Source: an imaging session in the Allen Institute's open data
# Inhibition changes hands in the visual cortex when a mouse stops running

This mouse was supposed to lick whenever a flashed picture changed. It earned one reward in an hour. It spent about fifty minutes mostly running, then sat almost still while the pictures kept coming. The session therefore shows the same 711 inhibitory neurons of primary visual cortex meeting the same pictures in two bodily states, with licking and reward almost absent.

When the mouse stopped, three quarters of these neurons quietened. A small group near the surface did the opposite, and stayed highly active for most of the time that the mouse sat and the pictures flashed. When the flashes ended, that steady activity gave way to occasional bouts. Stillness also weakened the population's answer to a repeated picture, and the last ten minutes brought a new answer to a missing one. The response to a changed picture lost only about a fifth.

## The circuit and the experiment

Other work divides cortical inhibitory neurons into a few families. Parvalbumin (PV) cells mostly inhibit the cell bodies of excitatory neurons, and somatostatin (SST) cells inhibit their dendrites. VIP cells mainly inhibit other inhibitory cells. Lamp5 cells, which include the neurogliaform type, spread slow inhibition through the upper layers. Their joint activity depends both on what the eye sees and on how aroused the animal is.

In this seven-month-old male, the calcium indicator jGCaMP8s was targeted to all inhibitory families at once, so any family name given to a cell below is a guess. The cells lay in a patch 400 µm wide, at seven depths from 98 to 388 µm, roughly from the top of layer 2 into layer 4. Each was sampled 9.5 times a second. Activity is given as the percentage change in fluorescence from baseline (ΔF/F).

Eight natural images, which at this stage of the protocol should be familiar from training, were flashed for 250 ms every 750 ms. One image repeated about a dozen times before another replaced it. There were 350 such changes, and 192 flashes were omitted. Five minutes of grey screen came before and after this hour, and a short film, shown ten times, closed the session.

The mouse drank five free rewards at the start, but licked promptly after only 3 of the 350 changes. It was running during 72% of flashes, at a median of 33 cm/s, and still during 23%.

Each cell's signal includes some light from the surrounding mesh of inhibitory axons and dendrites, the neuropil. Where this matters, I also give a strict figure, with the whole surrounding signal removed. That probably removes some real signal too.

## A shallow minority becomes active when the mouse stops

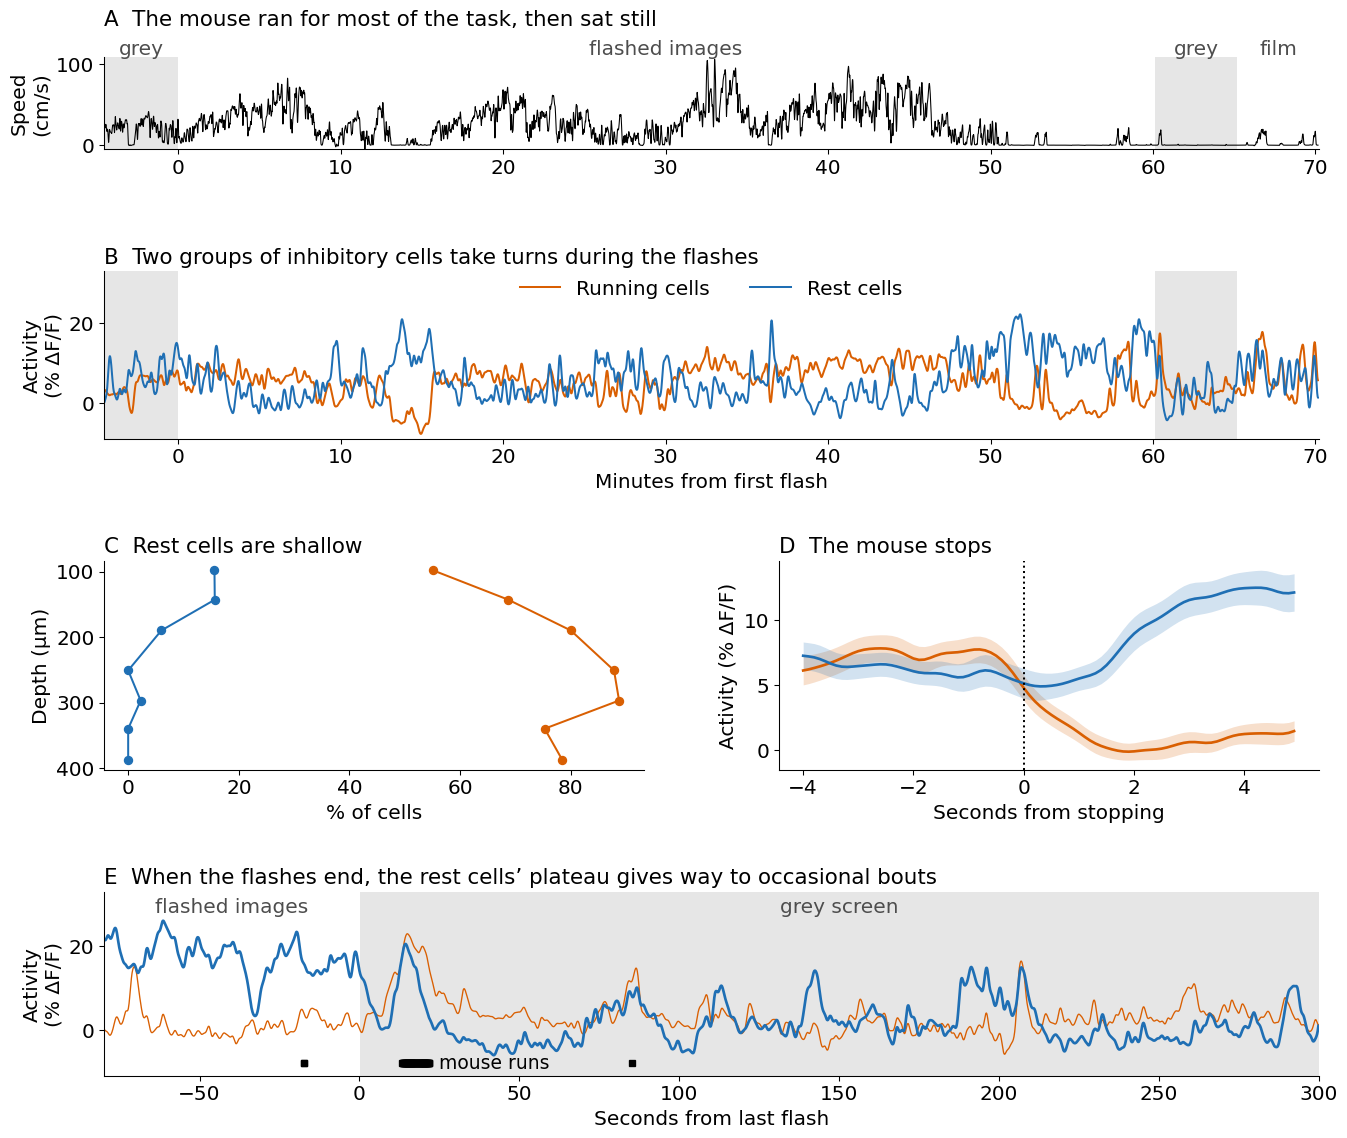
Of the 711 cells, 540 (76%; strictly 415) were more active during running in both halves of the hour. These running cells were the majority at every depth, and their mean activity climbed from −1% in stillness to 10% above 60 cm/s.

Another 44 cells (6%) consistently preferred stillness. These rest cells averaged 13% when the mouse was still, 6% at a moderate pace and 1% above 45 cm/s. They made up 16% of the cells at 98 and 143 µm, but only 3 of the 387 cells below 250 µm. They were too few to offset the others, and mean activity fell in stillness at every depth. Their preference was stable. Of 40 cells that strongly favoured stillness in the first half hour, 38 still favoured it in the second, compared with 13% of cells in general.

The handover was staggered. Across 23 stops, the running cells began to fall as the wheel slowed and were halfway down 0.2 s after it halted. The rest cells were halfway up only after about 2 s, and they rose in 19 of the stops. Calcium signals are slow, so both times probably trail the firing by about a second. Tissue movement would be unlikely to produce such a stagger. Neuropil does not explain it either: around 41 of the 44 cells, the neuropil shifted the opposite way.

Other studies suggest two main candidates for these cells. On a grey screen, running suppresses many PV cells in upper layer 2/3 while tending to excite deeper ones, although it enlarges the visual responses of both (Dipoppa et al., 2018, Neuron). In molecularly identified cells, putative PV basket cells and one neurogliaform subtype are among those most active in still, synchronized states, whereas most VIP cells prefer running (Bugeon et al., 2022, Nature). Either candidate fits the depth seen here. The stagger could mean that the rest cells are released from inhibition by the running cells, or that they wait for a neuromodulator such as acetylcholine to fade.

## The rest cells' plateau ends with the flashes

Stillness alone did not keep the rest cells active. The mouse was motionless when the last picture went off, and their activity fell from about 16% to zero in six seconds. Over the still part of the grey period that followed, they averaged 1%, against 14% during the last ten minutes of flashes, although brief bouts still reached about 15%. All 44 cells dropped. So did 37 of the 40 cells identified from the first half hour alone, which makes selection an unlikely cause. The running cells did not drop. The film then brought the rest cells partly back, to 6%.

During the flashes, what they carried was mainly a plateau. Each flash added a ripple of less than 1% to a level more than ten times higher, and that level was high for all eight images (9 to 17%). Slow calcium could smooth flash-by-flash firing into such a plateau.

Running did not always suppress them. They surged during a brief run just after the flashes ended, and during the film they were more active in short runs than in stillness (11% against 6%). Nor did they strictly need a picture. On the opening grey screen they averaged about 6% while the mouse ran, and 9% during its 30 s of stillness, much of which it spent licking.

My reading is that these cells follow excitation from the local network, which vision or arousal can supply, and that sustained running holds them down. On that reading, a cell's preference for rest depends on what is on the screen. The flashes ended only once, however, and without a pupil measurement I cannot exclude a shift in alertness at that moment.

## A changed picture triples the response, though the mouse does not report it

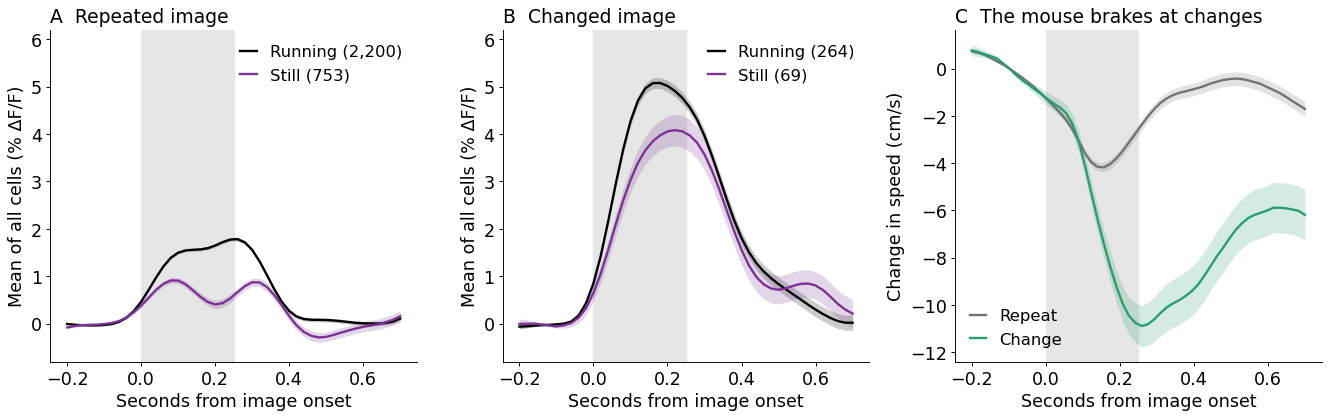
A repeated image raised the population's mean activity by 1.2%. A changed image raised it by 3.8%, about three times as much (strictly, four times). The burst reached half its height roughly 60 ms after the image appeared. In all, 547 cells (77%) responded significantly more to the change than to the flash before it, and none responded less. The strict counts were 192 and 2.

The excess appeared for all eight images and at every depth. It lasted one flash: during running, successive responses were 4.0%, 1.0% and 1.4%. It also did not wear off, staying between 3.7 and 4.4% through fifty minutes in which changes brought almost no water.

The changes did reach the mouse's behaviour. From a speed of about 41 cm/s, it slowed by 10 cm/s within 0.2 to 0.4 s of a change, compared with 1.6 cm/s after a repeat. Its failure to lick was thus not a failure to see. Nor did braking cause the neural burst. On 56 changes without any slowing the response was 3.7%, against 4.0% on those with slowing.

The likely mechanism is adaptation in the excitatory input. One showing weakens the pathways that an image uses, and a different image arrives through fresher ones. Inhibitory cells that pool many such inputs would then answer almost any change. A signal this early, which survives without licking or reward, needs no decision behind it. Whether task engagement would enlarge it cannot be judged here.

## Stillness hollows out the response to a repeated picture

During running, the population stayed active throughout each repeated flash. In stillness, the response split into two small peaks, one about 0.1 s after the image appeared and one just after it vanished. In the trough between them, 0.2 s into the flash, the response was 0.5%, down from 1.6% during running.

A changed picture produced no such trough. At the same moment its response was 4.0% in stillness and 4.9% during running. Both responses lost about one percentage point, as if by subtraction, so the ratio of change to repeat at that moment grew from about three to about eight. Earlier, at 0.1 s, stillness simply scaled both down by roughly a third.

This was not a gradual decline of the preparation. When the mouse ran briefly during the last ten minutes, the repeated response returned to about 1.8%, while still periods around those runs gave 0.3%. The loss was clear for six of the eight images and slight or absent for the other two.

A plausible explanation is that arousal lets weak, adapted input sustain cortical activity, whereas in a quiet cortex only fresh input can. The two peaks could be separate onset and offset responses. They could also be two cycles of the 3 to 6 Hz rhythm that visual cortex shows during pauses in running (Nitzan and Buzsáki, 2025, Science Advances).

It is tempting to blame the rest cells for the trough, but the data give little support. Within still periods, their activity barely predicted the deeper cells' next response (correlation −0.06, allowing for the image and the starting level).

## Different cells fill the gap left by a missing picture

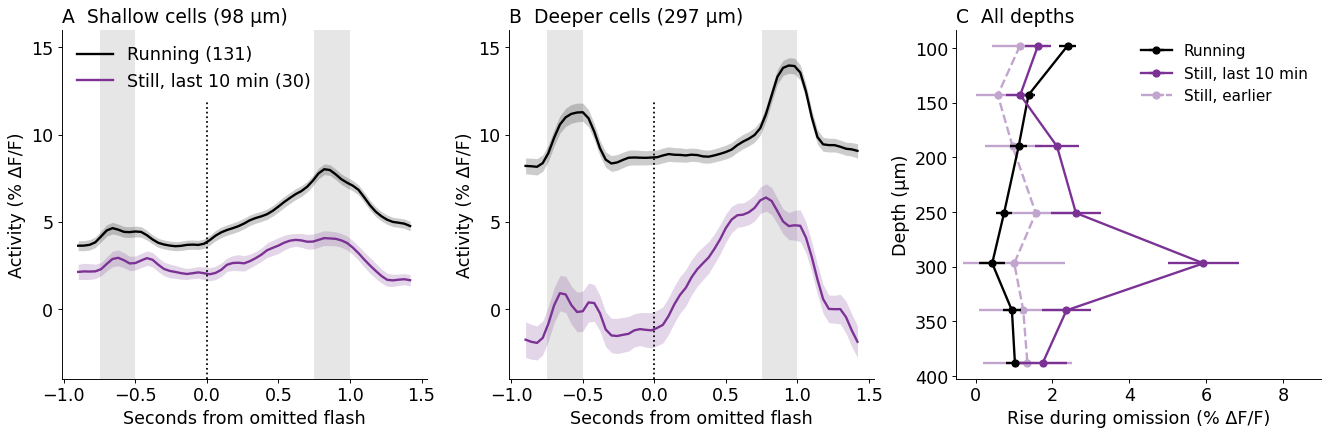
When a flash was omitted during running, 211 cells (30%; strictly 155) increased their activity and 51 decreased it. The rising cells were commonest near the surface, making up 47% of cells at 98 µm and 18% at 297 µm. Only two were rest cells. Their ramp began about 0.2 s before the flash was due, doubled its slope afterwards, and turned down only after the next image arrived. It was present whether or not the mouse slowed.

This resembles the known behaviour of VIP cells, which ramp up between familiar images and ramp further through omissions (Garrett et al., 2020, eLife).

The unexpected result came in the last ten minutes. Cells at 297 µm had barely responded to omissions during running, rising by 0.6%. With the mouse still, they rose by 6.0%, about as much as they did for a changed picture. The strict figures were 0.1% and 3.8%, and a rise occurred on 26 of 30 omissions. Cells at 98 µm went the other way, from 2.5% to 1.6%. The pattern across cells was repeatable within each state (correlations of 0.84 and 0.68) but only weakly shared between states (0.27).

Stillness may not be the cause. Thirteen omissions during earlier, shorter rests gave only 1.0 ± 1.3% at 297 µm, while five during late, slow runs gave about 4%. The deep response may reflect falling arousal, or something else that developed late in the session. Its sharp peak at one depth is also uncertain, because fluorescence scales differ between depths.

The deep rise need not signal surprise. It started from about −1% and stopped short of the 9% that these cells held between flashes during running. On the final grey screen, they sat about 3 to 5% above their resting level between flashes. Deep cells with higher activity on grey also tended to rise more during omissions (correlation 0.43). My guess is that in a quiet cortex each flash leaves a period of suppression, and an omission gives the cells time to recover. Electrical recordings in this task likewise found that firing in visual cortex ramps through omissions without a distinct response at the expected moment (Nitzan and Buzsáki, 2025).

## The population identifies the picture almost perfectly, and its trace lingers

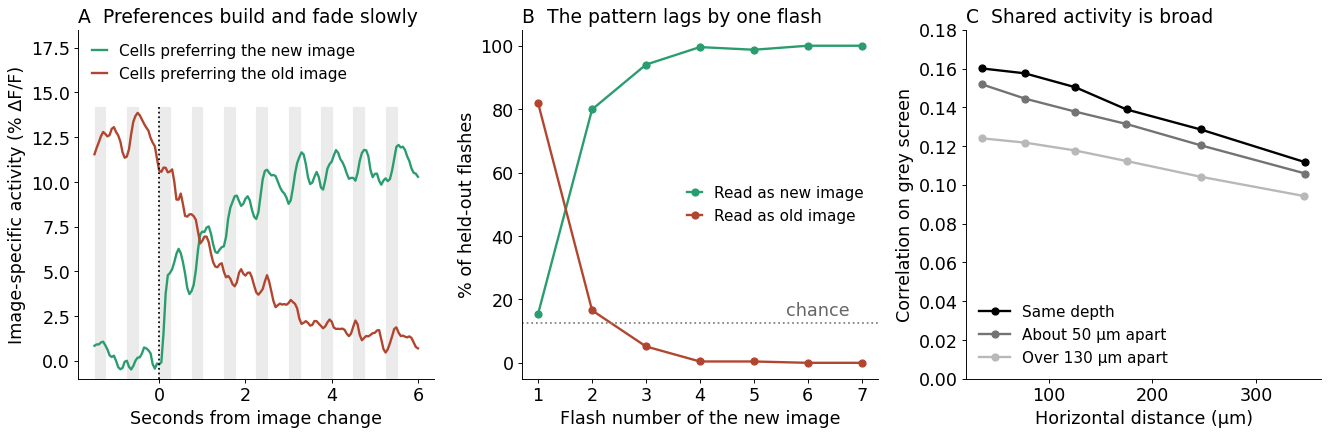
Inhibitory cells are usually broadly tuned, yet in 323 of these (45%; strictly 218) the rise at each flash depended on the image. The level sustained across repeats did so in 688 (97%; strictly 650). During running, the pattern across all cells identified a repeated image on 99.9% of held-out flashes, where chance is 12.5%. In stillness the figure was 86%. Removing the neuropil left both figures almost unchanged.

That pattern was slow to turn over. Matched against the patterns of well-repeated images, the first flash of a new image indicated the old image 82% of the time and the new one only 16%. The new image won on 80% of second flashes and 94% of third flashes. Late in an omission, more than a second after any picture had been visible, the pattern still identified the image 78% of the time.

In 102 strongly selective cells, the advantage for the preferred image built up over about four flashes. Once that image was replaced, it took about 1.2 s to halve. The cells did receive the new information promptly: the increment produced by the first flash identified the new image 65% of the time. That increment was simply added to a larger residue of the old one.

The most economical explanation is that calcium clears slowly from these cell bodies and sums over several flashes. The lag is therefore not evidence that the cells keep firing to hold a memory. One observation sits awkwardly with this account, since the shared burst after a change mostly disappears within about 0.2 s of the image ending. That burst may contain more neuropil signal, or be followed by a pause in firing. Recordings of spikes would settle the matter.

## Group membership matters more than distance

With nothing on the screen, the cells still fluctuated together. In the still part of the final grey screen, pairs at the same depth and less than 50 µm apart had a mean correlation of 0.16, which fell only to 0.11 beyond 300 µm. The strict values were 0.07 and 0.05. Pairs separated by more than 130 µm in depth were less alike, at 0.12 and 0.09.

Similarity of image preference, judged by the rise at each flash, faded more steeply. For cells at adjacent depths it dropped from 0.20 to 0.08 over the same horizontal range (strictly, 0.06 to 0.01). Both horizontal gradients exceeded those in all 500 shuffles of cell position. The map of visual space may contribute, because neighbours view the same part of each picture. Judged by sustained levels, however, the similarity barely faded (0.23 to 0.20).

The rest cells cut across this geography. Two of them more than 200 µm apart correlated at 0.25 on the grey screen, while a rest cell and a shallow running cell within 50 µm horizontally correlated at only 0.06. The group thus stayed coordinated even when its mean activity was low. Shared input could do this, as could the electrical coupling known to link inhibitory cells of one type.

Spontaneous activity shared more of its structure with the variability of evoked activity than with tuning. Pairs that fluctuated together on grey also varied together in level from flash to flash, after allowing for image and running speed (correlation across pairs 0.41 to 0.45). Their spontaneous coupling only weakly predicted whether the same images kept them active (about 0.15).

Almost no cell stood outside all this. Only one showed no effect of flashes, image identity, changes, omissions or film. Under the strict measure 38 cells (5%) showed none; they tended to have weak signals, and 28 of them still tracked running or rest. The share of cells excited by an ordinary repeated flash is much less certain, at 90% by the standard measure and 48% by the strict one. Cells that were truly silent may never have been detected.

## What this session adds

In this one mouse, inhibition had a dependable part and a variable part. The fast, widespread response to a changed picture persisted through running, stillness and an hour with almost no reward. The background level and the response to repetition varied with the animal's state, and the activity during gaps varied with depth and shifted late in the session. The most distinctive element was a coordinated group of shallow cells that was most persistently active when a motionless animal faced flashing pictures. Identifying those cells molecularly, and switching the flashes on and off repeatedly during rest, would test whether they form a single type with that role.

